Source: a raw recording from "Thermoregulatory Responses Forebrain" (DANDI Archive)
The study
Head-fixed larval zebrafish are warmed by a laser in a randomly fluctuating wave while forebrain activity is imaged by two-photon microscopy, one plane at a time, and the tail is tracked.

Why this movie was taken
It is one of many recordings surveying forebrain planes in several fish, and was not chosen for its content. It shows plane 9 of 30 of the ventral forebrain in a 5-day-old mitfa -/- (pigment-free) larva; neighbouring midbrain, autofluorescent skin and eyes may be in view. Left: green is nuclear GCaMP6s (elavl3:H2B, nearly all neurons), brightening slowly with activity; magenta is a still mean image of vglut2a:mCherry (glutamatergic neurons). Right: GCaMP6s rise above each pixel's 30th percentile, scaled for photon noise; speckle is noise, and edges can flash with fish or eye movement. The clip covers 250 s in 150 frames (about 1.7 s each, 4 raw frames averaged, then smoothed in time and space); pixels are 1 µm. No motion or bleaching correction. Temperature runs from 25.1 to 28.5 °C: high at about 60-80 s, with later peaks near 168 and 236 s, and lowest near 200 s. One tail movement was detected, at 65 s. Other planes cannot be seen.

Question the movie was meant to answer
Does neuronal activity in this plane change as temperature fluctuates, and if so where and when?

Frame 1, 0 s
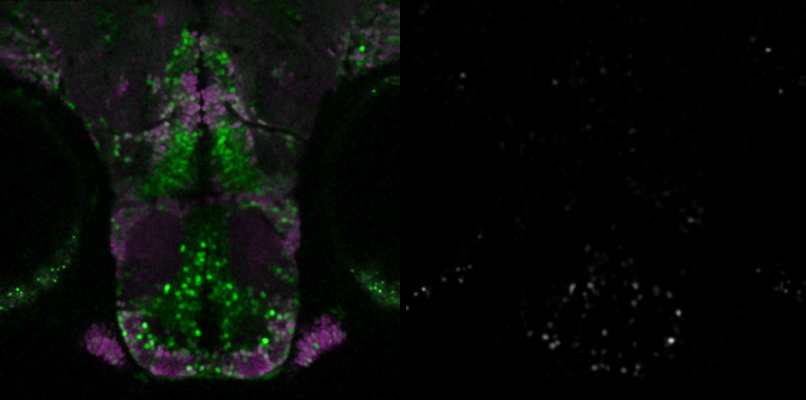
The ventral forebrain is seen from nose to midbrain, with its anterior end between the two olfactory epithelia, whose sensory neurons carry vglut2a:mCherry. The olfactory bulbs lie just inside them, with vglut2a-rich glutamatergic cells around the front and sides. Behind, a midline column of mostly vglut2a-negative neurons is probably subpallium, largely GABAergic in other work. It is flanked by telencephalic neuropil, which looks dark because H2B-GCaMP6s fills nuclei, not axons and dendrites. Past a commissure-like band, dense paired vglut2a-poor clusters probably belong to the preoptic or prethalamic region, followed by a glutamatergic midline group.

In larval zebrafish, trigeminal and other sensory neurons detect warming and relay it through the hindbrain to forebrain areas, including the preoptic area, that help adjust swimming. The fluctuating heat tests which neurons follow temperature, its rate of change, or neither.

At the start, activity is sparse and regional. Scattered single nuclei in the bulbs and anterior subpallium exceed their own baselines on both sides, while the dense clusters behind stay near theirs despite bright GCaMP6s; brightness there probably reflects packed nuclei and resting calcium. One frame cannot separate heat responses from spontaneous or olfactory-circuit firing. Spots along the eye margins are not brain activity.

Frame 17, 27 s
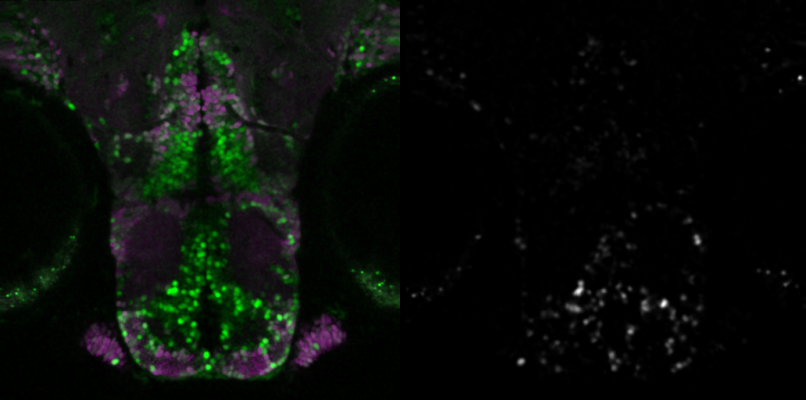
Neurons of the bulbs and anterior subpallium fire in brief bursts that recruit different groups rather than rising together. A few single nuclei lead at 5-8 s. By 13 s the back outer corners of both bulbs are active, among vglut2a-rich cells. A tight cluster on one side is still bright at 18 s, and by 22 s most have faded. At 27 s a broader burst fills both sides, strongest in mostly vglut2a-negative nuclei where bulb meets subpallium, with a few cells in the lateral telencephalon.

H2B-GCaMP6s decays over seconds, so the dip at 22 s suggests separate bouts. Near-synchronous activity on both sides points to shared input. One nucleus in one olfactory epithelium, probably a sensory neuron, brightens about threefold together with the 27 s burst, so that input may be nasal. Eye margins also flash at 13 s, so slight movement may add to that frame, but the later cell-sized signals are harder to explain that way.

The larger burst builds while temperature falls from 26.4 °C at 20 s to 25.6 °C at 28 s, so a response to cooling is as plausible as spontaneous firing; one case cannot decide. The dense preoptic or prethalamic clusters show only faint speckle.

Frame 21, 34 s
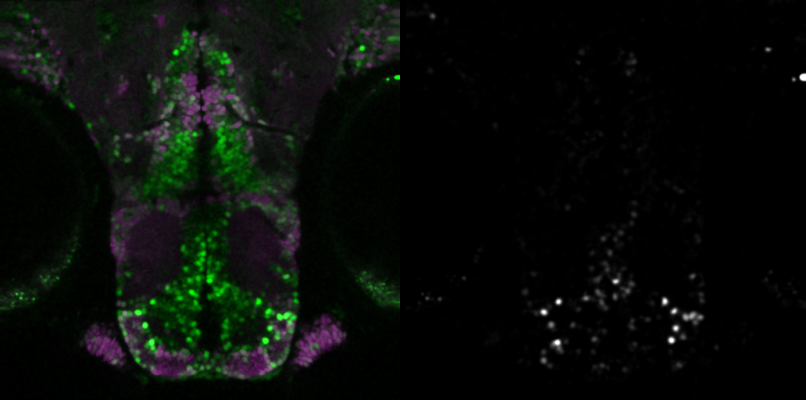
The burst passes from one set of neurons to another. Nuclei where bulb meets subpallium peak around 27-29 s, and most fade by 32-34 s, as does the lateral telencephalic pair. The bright olfactory-epithelium nucleus fades with them. Meanwhile, sparse nuclei in the outer parts of both bulbs climb from about 30 s and dominate by 34 s, including clusters in the vglut2a-rich back outer corners that were also active at 13 s. Weak activity lingers in the midline subpallium, where one nucleus brightens at 34 s.

The handover falls where temperature turns from cooling to warming, at about 28 s. The inner set may therefore follow cooling and the outer set its end or the rewarming, rather than activity spreading across the bulb; the order takes seconds, far slower than axonal conduction. The outer nuclei lie along or near the vglut2a-rich rim and could be mitral cells or local interneurons; their identity is unresolved. Because the corner cells also fired at 13-18 s without clear warming, warming alone does not explain them.

The dense clusters behind remain near baseline, giving no sign of a temperature response there so far.

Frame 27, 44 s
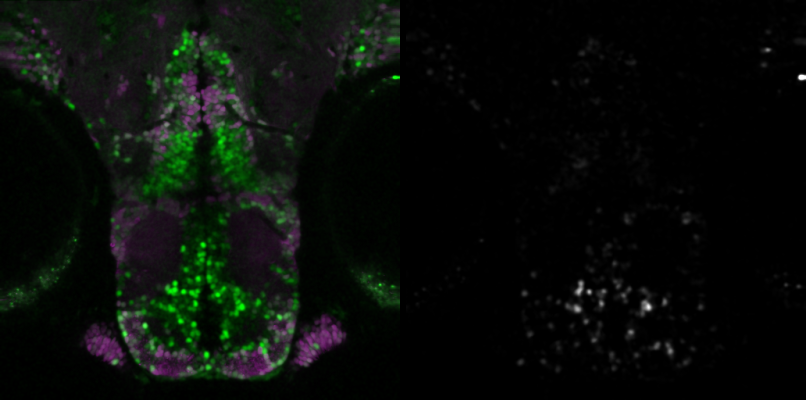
The bulb-subpallium circuit goes quiet and then starts a new bout as the fish cools again. The outer bulb nuclei that led at 34 s stay bright through about 37 s, then fade to near baseline by 42 s. That slow fall is about what nuclear GCaMP6s decay alone would give, so their firing probably stopped well before the signal did.

Mostly vglut2a-negative nuclei where bulb meets subpallium begin rising at 42 s and brighten sharply on both sides by 44 s, with weaker recruitment inside the bulbs. The same nucleus in one olfactory epithelium rises with them. Temperature has been falling since 36-38 s, as it fell before the 27-29 s peak, so both inner bouts follow cooling by a few seconds. A cooling-driven input to both bulbs therefore fits better than reciprocal inhibition between inner and outer cells, although two cases are few.

One preoptic or prethalamic cluster rises diffusely from 42 s, while the other does not. The surrounding tissue holds its position, so this is probably a weak population response in that cluster.

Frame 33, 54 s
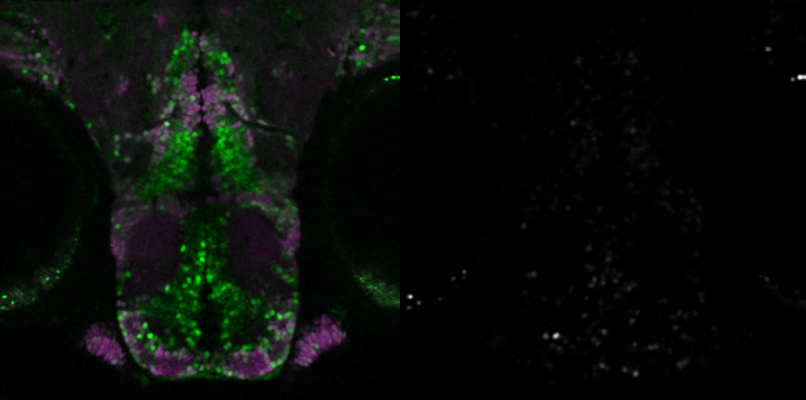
The inner bout ends as cooling stops, and a much weaker outer phase follows. The mostly vglut2a-negative nuclei where bulb meets subpallium peak on both sides at about 45-47 s, when temperature reaches its local minimum. They begin falling at 49 s and are near baseline by 52-54 s, as rewarming starts. The olfactory-epithelium nucleus peaks and fades with them, so the nose and the inner bulb share this time course for a second time. By 52-54 s an adjacent pair in the outer part of one bulb stands out. This loosely repeats the earlier inner-to-outer order, but with few cells and mainly on one side.

One preoptic or prethalamic cluster rises by about 15% as temperature falls, is highest near 47 s and then weakens; its partner changes little. The tissue stays in place, so a focus shift is unlikely to explain it. Its rise and fall alongside the inner bout suggest a one-sided, cooling-associated population response, weak in each cell but shared by many.

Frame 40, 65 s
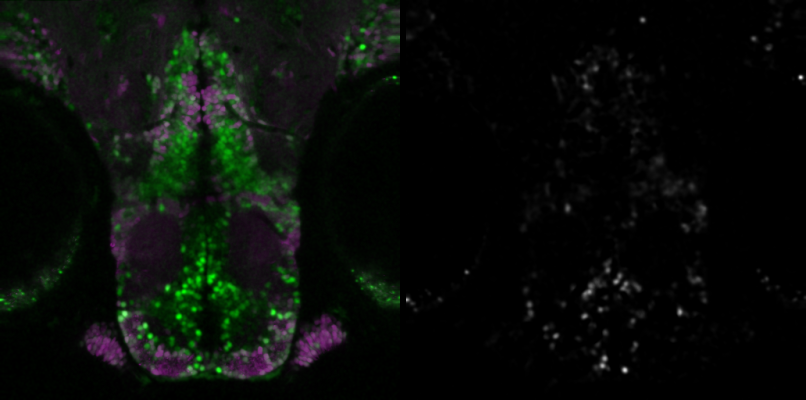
As temperature climbs to its highest value, the nuclei that fired during cooling fall silent and a different set appears in the same places. Mostly vglut2a-negative nuclei at the bulb-subpallium border, a cluster in one bulb's back outer corner and a few front-midline nuclei brighten from 57 s, more join through 62-64 s, and single neurons near the posterior glutamatergic midline group brighten too. The olfactory-epithelium nucleus stays dark throughout.

These cells could be warming-responsive. However, immobile landmarks, including neuropil borders, a tract and the olfactory epithelium, change shape together over 55-66 s. Heating has therefore probably moved the tissue through the imaging plane, bringing other nuclei into view, so how much of this is firing is unresolved. The change precedes the tail movement at 65 s by about 8 s, so that movement did not start it.

The weak rise along the outer edge of one preoptic or prethalamic cluster and the adjoining telencephalon grows with the same displacement. Its jump at 65 s, with streaky signal behind, adds the mechanical effect of the tail movement.

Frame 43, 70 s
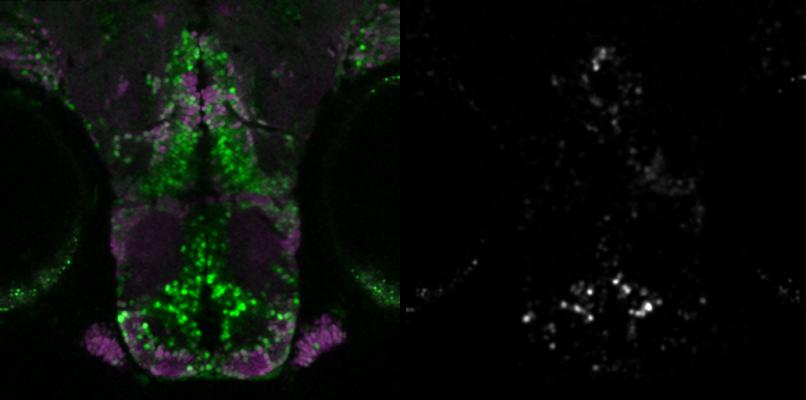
The cooling-associated neurons return as soon as temperature turns down from its peak. From 67 s mostly vglut2a-negative nuclei at the bulb-subpallium border, and a second set just in front of them on both sides, brighten strongly and dominate by 69-70 s. Temperature has been slipping from 28.4 °C at 64 s, so although the fish is still warm, it is cooling. The olfactory-epithelium nucleus also begins to rise. Front-midline and many outer bulb nuclei fade as the tissue returns to its usual plane, so this is a change of cells rather than one bout concentrating.

The posterior glutamatergic midline group, nuclei behind it and parts of the dense clusters also brighten at 67-69 s. This follows the tail movement at 65 s, and distinct nuclei stay bright at 70 s when nearby landmarks are almost back in place, so part of it is probably movement- or arousal-related firing. Heat cannot be separated from it.

The one-sided patch beside the preoptic or prethalamic cluster is brightest at 69 s. It was already rising with the warming-linked displacement, so it remains a mixture of tissue shift and possible activity.

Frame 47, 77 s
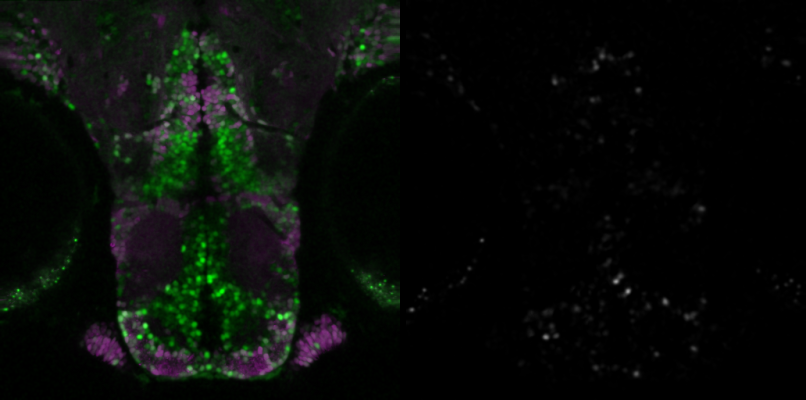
The bout ends as neurons along the back of both bulbs fall silent when temperature stops falling, although the fish is still warm. The strongest nuclei hold through about 72 s, then dim together to near baseline by 77 s, a fall slow enough to be mostly GCaMP6s decay after firing stopped. The olfactory-epithelium nucleus peaks weakly near 74 s and fades with them. Temperature levels off near 27.9 °C from 72 s, so these cells appear to follow the rate of cooling rather than warmth or cold itself. A small group at the midline end of the bulb-subpallium border outlasts them.

From 74 s, weaker activity shifts to the outer bulbs: a few nuclei on one side and, on the other, a lateral nucleus that peaks around 74-76 s, then a faint pair in the back outer corner. This again loosely repeats the inner-to-outer order.

The posterior midline nuclei also weaken over several seconds, as expected for a transient response to the movement at 65 s. The patch beside the preoptic or prethalamic cluster fades to faint speckle on both sides, consistent with tissue settling.

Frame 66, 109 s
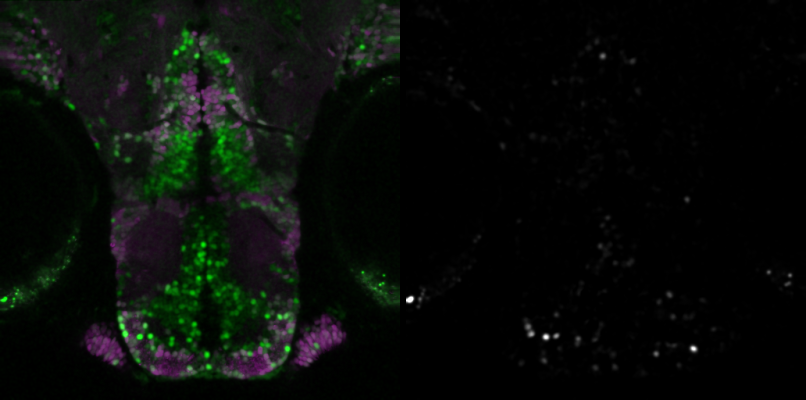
Inner-bulb neurons keep bursting after the warm period, and each burst follows a fall in temperature. The outer phase strengthens by 82 s, with an adjacent pair in one bulb and a cluster in the other bulb's vglut2a-rich back outer corner. As temperature drops from 28.0 to 27.2 °C over 80-88 s, a burst spreads by 87 s through both bulbs and the mostly vglut2a-negative bulb-subpallium border, while the corner cluster dims. Most cells are near baseline by 94 s, when temperature has briefly steadied. A second, smaller dip at 96-102 s is followed by a weaker bout that peaks at about 102-104 s. The olfactory-epithelium nucleus rises and falls with both, which makes a cooling-driven nasal or shared input more likely than spontaneous bursting.

Outer ensembles behave differently. The adjacent pair returns by 99 s and stays active, and by 109 s, with the inner border quiet, the pair, its rim neighbours and a nucleus across the midline are bright. The pair's return after dimming implies renewed firing. The pair and cluster are probably distinct ensembles, since they do not always fire together.

The preoptic or prethalamic clusters stay near baseline; farther back, only isolated nuclei brighten.

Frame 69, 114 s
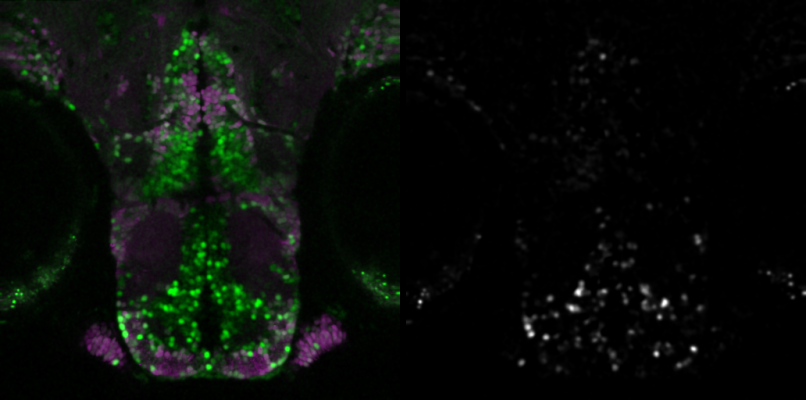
The bulb-subpallium circuit enters one of its broadest bouts so far, during the longest and largest fall in temperature since the start. Temperature drops from 26.9 °C at 108 s to 25.7 °C by 116 s. The rim neurons and the nucleus across the midline are already firing at 109 s. Mostly vglut2a-negative nuclei at the inner border begin to rise at 111 s and climb steeply on both sides through 112-114 s, joined by scattered bulb and midline subpallial nuclei and a small lateral telencephalic group on one side. The nucleus in one olfactory epithelium climbs with them.

Every earlier inner-border bout also followed a fall, so cooling rate now looks like the main trigger for these cells. The rim neighbours brighten along with the inner border, which weakens simple reciprocal inhibition between outer and inner zones. The adjacent pair starts to dim, so it does not share the same drive.

A diffuse rise appears in one preoptic or prethalamic cluster but not the other, as at 42-50 s, again during cooling. The tissue is close to its usual position, so weak co-recruitment is more likely than movement.

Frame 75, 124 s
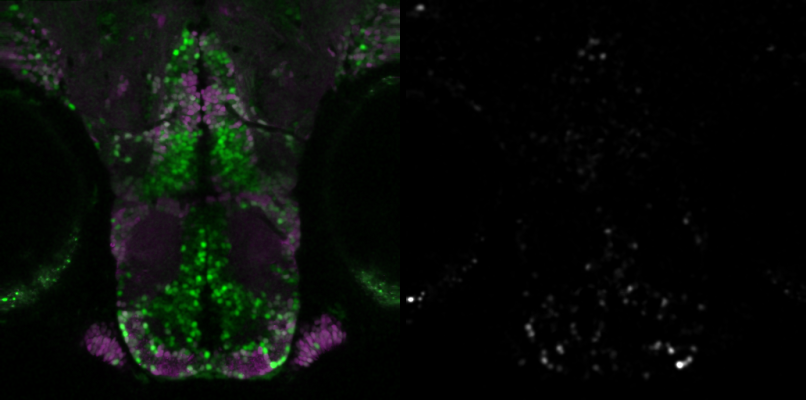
The broad bout peaks and then shuts down across both bulbs and the subpallium as cooling ends, leaving firing concentrated at one bulb's rim. Mostly vglut2a-negative inner-border nuclei are brightest at about 116-117 s, with midline subpallial cells. The lateral telencephalic group now has a counterpart on the other side, so its recruitment is bilateral. Temperature bottoms at about 119 s, and these populations and the olfactory-epithelium nucleus dim together from 119-121 s and are near baseline by 124-126 s. A constant 25.6-25.9 °C, among the coldest values so far, does not keep them firing, which again points to cooling rate rather than cold.

Meanwhile, a small group at the front outer rim of one bulb brightens from 116-117 s and stays strong through 124 s. These cells must still be firing or have fired later than the rest, which repeats the loose inner-to-outer order, although mainly on one side.

One preoptic or prethalamic cluster stays raised through about 121 s, up by about 15% at its peak, and fades with the bout while its partner stays flat. This supports a one-sided co-recruitment during cooling.

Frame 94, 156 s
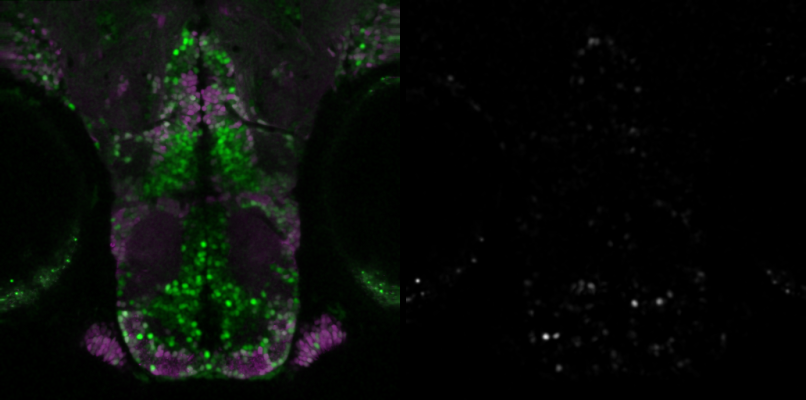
The olfactory bulbs shift from broad bouts to sparse but persistent firing while temperature stays nearly steady. The rim group stays bright through about 129 s, by which time a few midline subpallial nuclei stand out too, then dims by 134 s, when most of the plane is near baseline. By 141 s an adjacent pair in one outer bulb, the pair seen around 82-109 s, is strongly active, and it remains so through 156 s. That is too long for nuclear GCaMP6s decay after a single burst, so these cells probably fire repeatedly or tonically, at temperatures where the inner border is mostly quiet.

Around the pair, a weak, wider bout at about 145 s recruits both bulbs and the inner border, including some rim cells, together with the olfactory-epithelium nucleus. It follows a fall of only about 0.3 °C from 136 to 144 s, so the small bout matches a small dip. It thins by 151 s, and by 156 s two nuclei at the back of the other bulb stand out. Separate ensembles thus come and go while the pair persists, which favours cell-specific excitability or input for the pair over the cooling-linked drive.

The preoptic or prethalamic clusters stay near baseline, and a few posterior midline nuclei flicker weakly.

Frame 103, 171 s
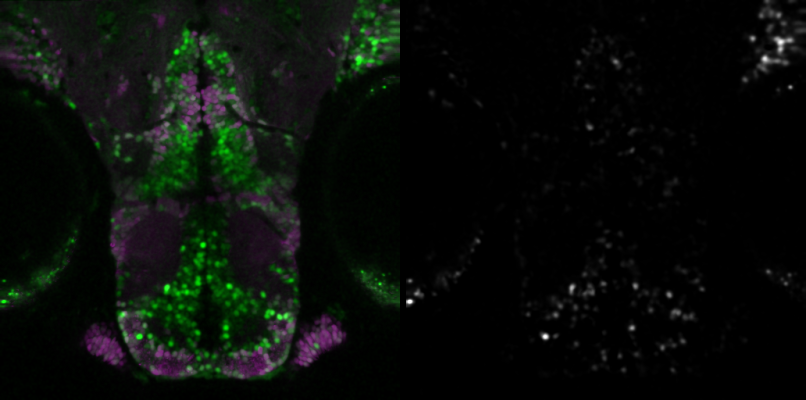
Two different populations are active in turn as temperature dips slightly and then climbs to its 168 s peak. A weak bout at 158-161 s, with the olfactory-epithelium nucleus and a lateral telencephalic group on one side, follows a dip of about 0.3 °C and is over by 164 s. During the warming that follows, those cells are silent while other nuclei appear at the inner border on both sides, with midline bulb cells and a tight group at one bulb's back outer corner. The persistent pair dims around 161 s, so its firing was not continuous; by 171 s one member dominates.

Many of the nuclei seen at 164-168 s, including those beside and behind the posterior glutamatergic midline group, were also seen at 57-65 s. Landmarks shift slightly on both occasions, so warming probably displaces the tissue, and warmth sensitivity of these cells is not established. The outer edge of one preoptic or prethalamic cluster brightens in the same way.

Behind one eye, a vglut2a-containing population, probably trigeminal ganglion though possibly midbrain, brightens abruptly from 167 s. Many separate nuclei rise severalfold in place while the tissue barely moves, so these neurons are firing, without a detected tail movement. The stronger 60-80 s warming evoked no such burst, so heat alone is not a sufficient cause.

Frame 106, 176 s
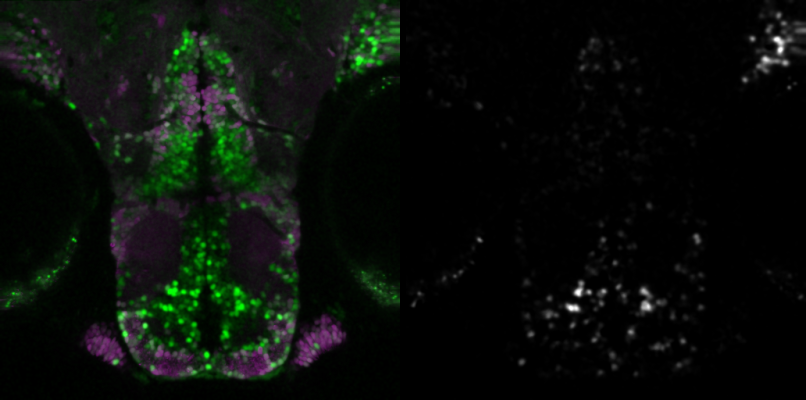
Once temperature turns down from its 168 s peak, the cooling-associated neurons take over along the back of both bulbs. Individual nuclei that led at 171 s fade, including the remaining member of the persistent pair. From 173 s, mostly vglut2a-negative nuclei at the inner border and a second set just in front climb together on both sides, and they are still brightening at 176 s. The olfactory-epithelium nucleus turns on with them. Unmoved neighbouring nuclei show that this is recruitment, not tissue shift.

A similar bilateral double set dominated at 69-70 s, which was also the moment when temperature began to fall from a peak. Both sets therefore fit the onset of cooling better than warmth, and no tail movement was detected this time, so motor feedback is not needed.

Posterior midline nuclei stay weakly active, and the preoptic or prethalamic clusters are only beginning to rise on one side. The population behind one eye passes its peak at about 173 s and is already declining, as expected for calcium decaying after a burst.

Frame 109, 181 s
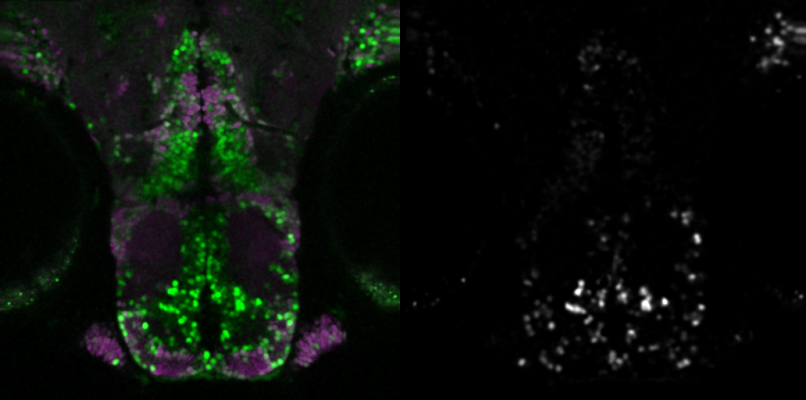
The back-of-bulb bout grows into the strongest so far as cooling continues, adding new neurons while its first ones keep firing. Temperature falls steadily from 27.6 °C at 168 s to about 25.9 °C at 180 s. The bilateral double set of mostly vglut2a-negative nuclei strengthens through 180 s and holds to 181 s. A neighbouring nucleus on one side climbs steeply from 178 s, and scattered outer-rim and front-midline bulb nuclei follow. The lateral telencephalic group joins strongly on one side and only faintly on the other, so shared drive probably reaches the two hemispheres unequally. The olfactory-epithelium nucleus stays near its maximum throughout.

This is among the largest and longest falls of the recording, and it brings the largest bout. A delayed response to the earlier warmth would not explain why bouts followed every previous fall, including those from cool starting points, so sustained cooling is the better explanation.

One preoptic or prethalamic cluster rises by about 15% with the bout, as at 47 and 117 s, while the other barely changes. A thin midline streak appears simultaneously, so slight displacement could contribute. The population behind the eye has dropped to about half its peak signal.

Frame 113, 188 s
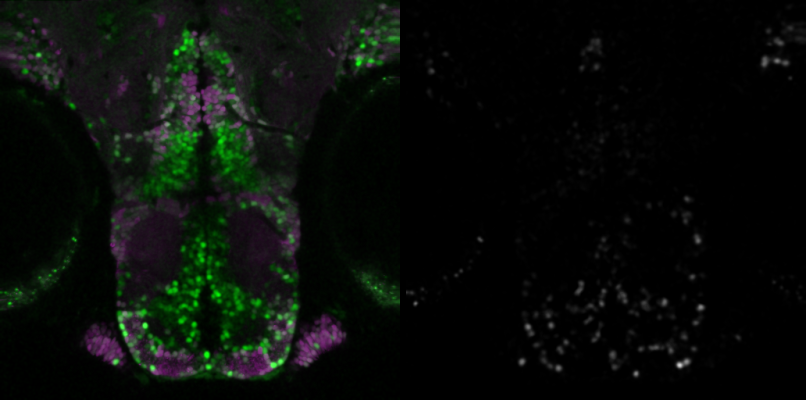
The broad bout shuts down across the bulbs and subpallium as cooling pauses. Temperature reaches a local minimum of about 25.6 °C at 184 s and then edges up by 188 s. Recruitment peaks at about 181-183 s, then nearly all active groups dim together, including the lateral telencephalic cells. The olfactory-epithelium nucleus falls from about 186 s. The early-recruited nuclei just in front of the inner border fade fastest, while the later-joining outer-rim and front-midline bulb nuclei lose less. By 188 s, a small group at one bulb's front outer rim is the brightest in the forebrain. This repeats the loose inner-to-outer order. Most of the fall could be nuclear GCaMP6s decay after firing stopped around 183 s, so the remaining glow need not mean continued firing.

Earlier inner bouts also ended when temperature levelled off or turned up, at warm and cool values alike, so the end of cooling rather than any one temperature probably stops them.

The signal in one preoptic or prethalamic cluster subsides with the bout, as at 119-124 s. A few posterior midline nuclei stay weakly active on one side. The population behind the eye keeps declining smoothly, like calcium clearing after a single burst.

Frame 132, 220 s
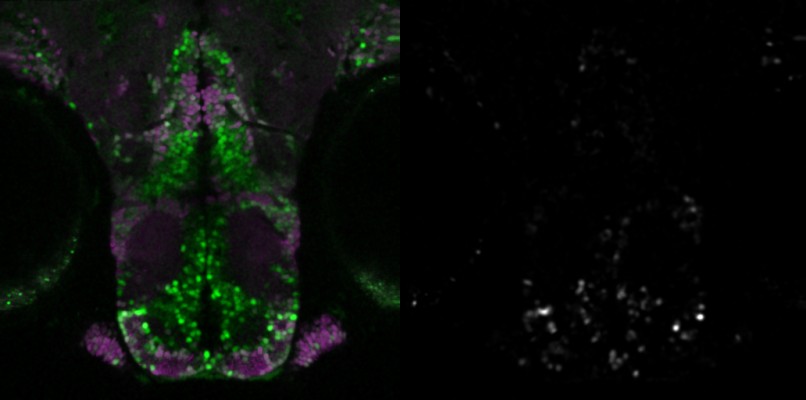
Neurons of the bulbs and subpallium start a new bout as temperature falls to the coldest point of the recording, so it is falling temperature, not warmth, that precedes it. The previous bout has largely faded by 193 s. From about 196 s, during the fall from 25.9 to 25.1 °C, a small group at the inner border on one side leads weak activity. By 200-202 s the bout spans the back of both bulbs and both vglut2a-rich back outer corners, with the olfactory-epithelium nucleus, and by 205 s the inner cells are already fading as temperature turns up. Its timing matches every earlier inner bout.

Most cells dim by 210 s, while one bulb's corner cluster, rising through 205-208 s, stays bright through 220 s, too long for GCaMP6s decay alone, so its cells probably keep firing independently of cooling. Around it, inner-border cells and the epithelial nucleus return weakly from 215 s, when temperature slips by only about 0.1 °C. By 220 s two outer nuclei of the opposite bulb are brightest, with weak lateral telencephalic activity on that side.

Posterior midline nuclei quieten by 193-198 s but brighten weakly around 201-205 s, so they are not active only in warmth. The preoptic or prethalamic clusters stay close to baseline. Signal behind the eye is weaker than before.

